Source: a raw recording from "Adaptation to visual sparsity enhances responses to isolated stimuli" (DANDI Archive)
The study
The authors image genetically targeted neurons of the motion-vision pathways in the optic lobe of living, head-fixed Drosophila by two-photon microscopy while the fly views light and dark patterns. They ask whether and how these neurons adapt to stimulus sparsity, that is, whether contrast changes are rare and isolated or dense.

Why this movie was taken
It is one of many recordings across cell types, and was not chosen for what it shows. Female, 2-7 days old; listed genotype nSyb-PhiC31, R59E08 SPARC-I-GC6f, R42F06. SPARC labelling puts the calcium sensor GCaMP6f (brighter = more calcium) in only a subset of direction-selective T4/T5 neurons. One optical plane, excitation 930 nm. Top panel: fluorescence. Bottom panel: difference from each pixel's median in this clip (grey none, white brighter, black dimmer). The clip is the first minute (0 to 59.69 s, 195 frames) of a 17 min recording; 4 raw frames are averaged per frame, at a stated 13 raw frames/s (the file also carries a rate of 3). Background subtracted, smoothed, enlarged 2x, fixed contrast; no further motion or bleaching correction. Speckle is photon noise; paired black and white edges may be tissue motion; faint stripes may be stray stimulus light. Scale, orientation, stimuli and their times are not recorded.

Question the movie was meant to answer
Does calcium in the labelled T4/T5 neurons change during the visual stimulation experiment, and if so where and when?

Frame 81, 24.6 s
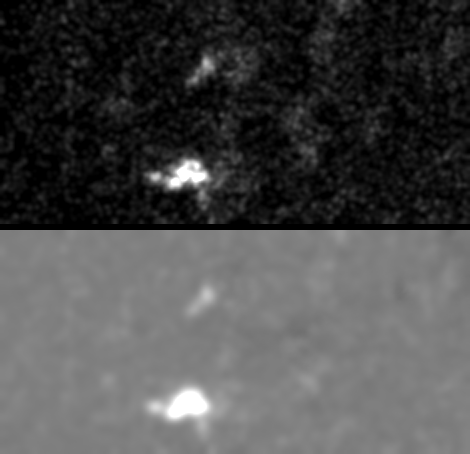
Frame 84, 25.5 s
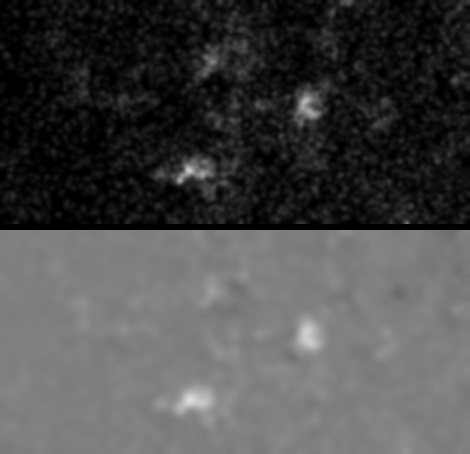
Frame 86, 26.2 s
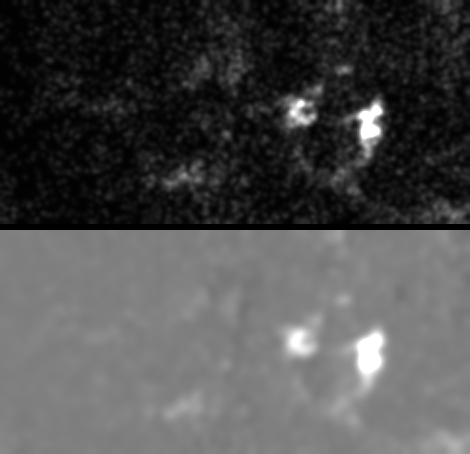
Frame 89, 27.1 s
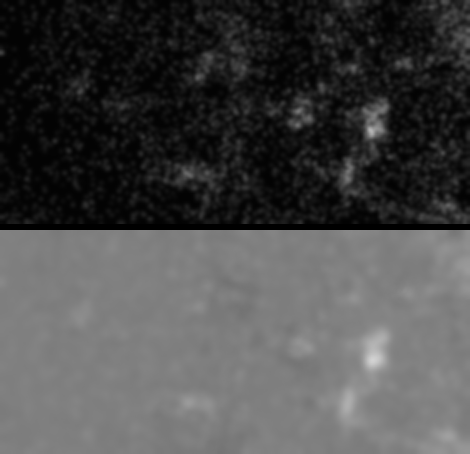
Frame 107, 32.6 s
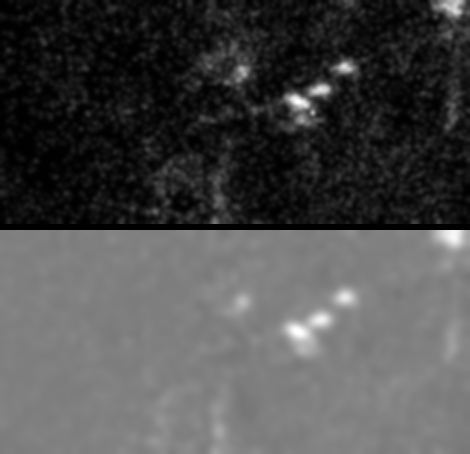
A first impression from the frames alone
Activity crosses the plane in opposite directions in two successive darkening epochs, through largely different neurites. Seen: during the first apparent darkening, activity starts at the second lower cluster (24.3 s), then the ring-like terminal (25.5 s), the outer boutons (25.8-26.2 s), the outer swelling of the row and the set-apart terminal (26.2-26.5 s). During the second, the set-apart terminal leads (44.9 s), followed by the row (45.5 s), the beaded neurite (46.5 s) and the outlying chain at the opposite side (47.4-47.7 s). The spatial order is thus reversed, and the strongest responders differ. The first sweep comes late in its light fall and the second at or before the start of its fall, as an edge entering from opposite sides of the display would produce. Established: T4/T5 axons are retinotopic and direction selective, so opposite edges should drive different cells at neighbouring map positions. Inference: the plane shows a retinotopic sweep in both directions, with neighbouring terminals of opposed preference. The notes describe each sequence separately but not the reversal.

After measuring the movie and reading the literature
Motion-neuron activity sweeps one way, then back
In a fly's motion-detecting neurons, activity crossed the image left to right during one darkening and right to left during the next; two of two other flies showed the same signs, less firmly in the first darkening, as expected if a dark edge moved one way and then the other, although no record of the stimulus exists.

T4 and T5 neurons report the direction of moving bright (T4) and dark (T5) edges and keep a map of visual space. The first reader saw activity cross a sparsely labelled plane one way in one darkening and the other way in the next. What cannot be tested comes first: there is no stimulus log, one trial per direction, and the source paper could not be opened.

The observation holds. In the first light fall, onsets run from the left chain (23.7 s) and lower cluster (24.3 s) through the ring (25.5 s) and outer boutons (25.8 s) to the set-apart terminal (26.2 s). In the second they run from the set-apart terminal (44.8 s) and row (45.1 s) through the bead (46.2 s) to the left chain (47.5 s). Rank correlations with x are +0.84 (10 sites) and -0.96 (7 sites). Shuffling whole components gives p 0.003 and 0 of 300, and no window or threshold changes the sign, although an unselected local-maximum analysis was not significant in the second epoch. Only 2 of 127 tiles answer both.

All three T4/T5 flies share one schedule of gradual light ramps and all three show the sign reversal. It is weaker elsewhere: at component level the second epoch holds in 2 of 2 other flies, the first in neither (p 0.057, 0.15). The bright epochs reverse in 2 of 3; the main movie's first bright epoch has no clean sweep. Tiles active in both dark epochs swap order in the densely labelled fly (111-113 tiles, -0.82 to -0.91; 15-17 components, p 0.14 to 0.001), but this is untestable in the main movie and absent in rec_16123903 (6 tiles). Relative to the light fall, activity is late then early in 2 of 3 flies; the third, whose light proxy is contaminated, does not flip.

The best account is an edge moving one way and then back over a retinotopic array of direction-selective processes, about 88% likely. Edge, axis and cell subtype are inferred. Two edges on different axes remain the main rival; dimming with cell-specific delays is less likely but not excluded by the main movie alone. Frame averaging cannot create or reverse sequences lasting 2-3 s.

This is expected biology. T4/T5 are retinotopic and split by direction and polarity (PMC5582866; PMC7069908), and one T4/T5 study opens its recordings with edges in four directions to find terminals (PMC13211874). A beaded neurite answering a bright epoch of one sign and a dark epoch of the other is a single-trial curiosity, most simply overlap. What the finding chiefly recovers is a likely stimulus schedule.

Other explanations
1. Full-field dimming with cell-specific latencies, different cells in each epoch: the sparse main movie alone does not exclude it, since only 2 tiles answer both. Against: order follows position in each epoch (p 0.003; 0 of 300), signs agree in 3 of 3 flies, same tiles reverse in 667, ramps are gradual. About 4%.
2. Edges along two different axes whose projections on image x have opposite sign: slopes are near equal and opposite in main (+0.85, -0.80) and y adds little in main dark epochs, but in 903 OFF1 y also contributes (rho_y +0.45, p 0.06). No log excludes it. About 6%.
3. Accidental order: about 1%.
4. Tissue drift, stray light or a self-propagating wave: processes light in place with neurite outlines, timing follows the light schedule shared by 3 flies. But control windows in the other flies are not all empty: 2 slopes occurred in steady light (903 -0.79, 12 tiles; 667 -0.69, 27 tiles), perhaps decaying tails, untested. About 1%.
5. 'Neighbouring terminals of opposed preference': seen as tiles preferring opposite epochs 12-24 px apart at closest (median 43-49 px). Whether these are adjacent lobula-plate layers, T4 or T5, or fibres of passage is untested; scale unknown.

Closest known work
Nearest: PMC13211874 (opened in part): T4/T5 recordings always started with ON and OFF edges moving in four directions, used to pick axon terminals by contrast and direction. Same: cells, probable stimulus and purpose. Differs: another study, 20 deg/s, ROI responses; no plot of reversed onset order in the passages read.
PMC5582866 (opened in part): T4/T5 subtypes tuned to four cardinal directions in four layers, columnar retinotopy, edge direction selectivity about 0.8. Explains different responders to opposite edges; no single-trial onset sweep in the passages read.
PMC7069908 (review, opened in part): T4 for ON, T5 for OFF, layers by direction. Same principle.
PMC5047565 (opened in part): direction maps of T4/T5 terminals under R42F06, gratings, so no travelling onset.
PMC5737883 (opened in part): T4/T5 dendrites, reverse-phi; not about onset order.
Left as new: only the single-trial display of the reversed order in sparse terminals, which follows from known retinotopy and direction tuning.

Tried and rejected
Withdrawn after recheck: same-tile dark-epoch reversal in rec_16123903 (-0.68, 9 tiles) vanishes with an OFF2 window ending at 49 s. Also withdrawn: the statement that dimming with cell-specific delays is impossible.
Plane fit on local maxima: main OFF2 not significant (R2 0.05, p 0.69), main ON1 not significant, 667 OFF1 p 0.10, 903 OFF1 p 0.08 and OFF2 p 0.12.
Half-maximum onsets put the set-apart terminal and foot at 48.7 s in OFF2 because of their plateau; 33% gives 44.8 and 45.5 s.
903 ON2 component shuffle p 0.19; 667 ON1 p 0.057 and ON2 p 0.053; main ON2 0 of 300.
667 OFF1 has an early right-hand group (bin median 23.1 s) that breaks the left-right order.
Light lag in the bright epochs: main flips (+2.4, -0.4 s) but 903 (+2.1, +0.3) and 667 (+0.9, +0.6) only shrink.
Mi1 and L3 as absence controls: schedules differ, so only used to show narrow onset spread (5-95% 0-0.6 s in 6 Mi1 events and 4 analysable L3 events); even there small rank correlations occurred (Mi1 up to 0.81), so rank correlation alone is not proof of a sweep. The spans here are 2-3 s.
ON3 is cut by the clip end and not interpreted.
Processing: averaging 4 raw frames (0.31 s) cannot make 2-3 s sequences or reverse their sign; per-frame background subtraction and changing noise alter detection, not order; one plane, no projection. The excerpt does limit the result to one trial per direction.

